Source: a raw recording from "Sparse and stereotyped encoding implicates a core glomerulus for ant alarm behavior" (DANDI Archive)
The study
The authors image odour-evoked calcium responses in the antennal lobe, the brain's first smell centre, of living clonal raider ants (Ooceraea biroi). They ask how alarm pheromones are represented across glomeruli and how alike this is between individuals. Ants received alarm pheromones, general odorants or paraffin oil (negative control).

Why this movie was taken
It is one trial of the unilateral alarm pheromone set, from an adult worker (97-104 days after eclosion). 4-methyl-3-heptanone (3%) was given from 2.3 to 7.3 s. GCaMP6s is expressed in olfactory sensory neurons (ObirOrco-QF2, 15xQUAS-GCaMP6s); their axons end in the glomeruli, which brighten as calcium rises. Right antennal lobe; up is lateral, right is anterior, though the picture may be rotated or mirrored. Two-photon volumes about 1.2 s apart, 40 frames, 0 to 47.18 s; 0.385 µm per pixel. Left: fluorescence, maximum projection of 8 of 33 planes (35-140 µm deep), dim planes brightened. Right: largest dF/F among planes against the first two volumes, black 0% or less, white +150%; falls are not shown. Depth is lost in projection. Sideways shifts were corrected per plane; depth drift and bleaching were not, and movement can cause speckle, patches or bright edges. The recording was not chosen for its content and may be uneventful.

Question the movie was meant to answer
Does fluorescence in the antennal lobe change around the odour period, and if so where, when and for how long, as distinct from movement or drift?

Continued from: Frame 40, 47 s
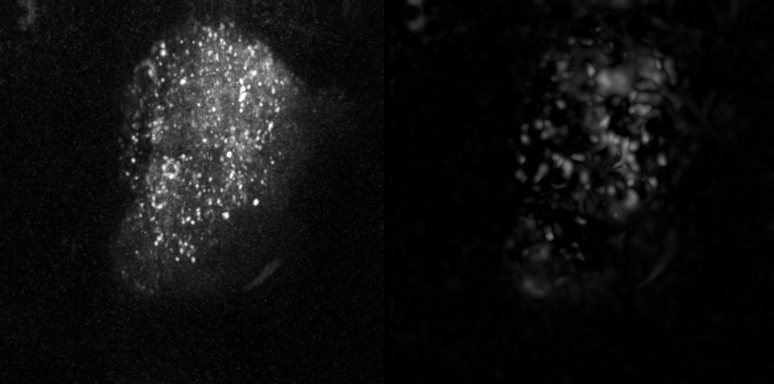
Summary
Olfactory sensory neurons carry odour information from the antenna to the antennal lobe, where GCaMP6s reports calcium in their axon terminals. At rest (0 s) these terminals outline the lobe. During 4-methyl-3-heptanone, terminals in one compact site near the lobe's margin, roughly 5 by 8 µm, gained signal from 2.4 s. They reached the top of the dF/F scale at 5 s and again at 7 s, with a short branch attached, while most of the lobe stayed much dimmer. A weaker, elongated signal along the opposite margin grew from 5 s, peaked at 12-13 s and faded smoothly to near baseline by about 30 s. This suggests sparse input, probably to one or two glomeruli. Older workers of this species had a median of two glomeruli responding to this pheromone, at a higher concentration [PMC11265976].

After the odour the main site dimmed to about 60% of its 7 s level by 10-11 s, and was still bright at 13 and 16-17 s. Depth displacement, clear from 6 s, repeatedly rearranged resting terminals and broke up the site (15, 18, 22 s). Its later reappearances (28, 33, 39, 44 s) probably reflect tissue re-entering the sampled planes. A broad wide-end patch, an oval (from 38 s) and a bright spot near the tapered end (from 16 s) arose too late for the odour.

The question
Yes, probably, at one site and perhaps a second. At the main site, the 5 and 7 s signals exceed every later one. Volumes in which the resting terminals lie most similarly 30 s or more later show less than half as much, so displacement alone is unlikely. The 6 s dip, the flanking patches and the curved rim fit movement better. In another trial of this ant with the same odour, terminals at the same place brightened more weakly from about 7 s. In another worker a round glomerulus, about 10 µm across, lit up at the corresponding place from about 5 to 6 s. The start at 2.4 s here is earlier than that, so its first part may be displacement.

The opposite-margin site also corresponds to one that lit up in both of those recordings. It was missed as a simple edge at first, and is dim enough that drift is not excluded. A spot near the tapered end, present from 2.4 s, is a weaker candidate.

Duration is only bounded. The main signal probably outlasted the odour by about 10 s while declining. After 17 s it cannot be separated from displacement, because the site's returns at 33 and 39 s show how large a displaced signal can be. In the other worker the response took until about 30 s to fade, so a long tail would not be unusual. No paraffin oil trial was available, so specificity to the pheromone is untested.

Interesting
1. The main site and its branch often brighten together (7, 16-17, 39 s). The branch could be incoming sensory axons or an adjoining glomerulus. I am moderately sure they are linked, but not how. Tracing axons in a high-resolution stack of the same lobe, with glomerular boundaries labelled, would tell.

2. Some resting terminals form rings (7, 47 s). Sensory axons may occupy a glomerulus's outer shell, as in honeybees [PMC4148592], leaving the core to other processes. Confidence is low, because sensor clumps or cell outlines could look similar. Synaptic staining with labelled projection neurons would test this.

3. Probable brain displacement begins during odour and recurs to 47 s. With the head glued and antennae restrained in this kind of preparation [PMC11265976], gut or muscle movement inside the head is likely; it could be spontaneous or an alarm-related reaction. I am fairly sure of the displacement but not its cause. Filming legs and abdomen during repeated pheromone and paraffin oil trials, with a calcium-insensitive reference fluorophore, would separate behaviour, movement and calcium.

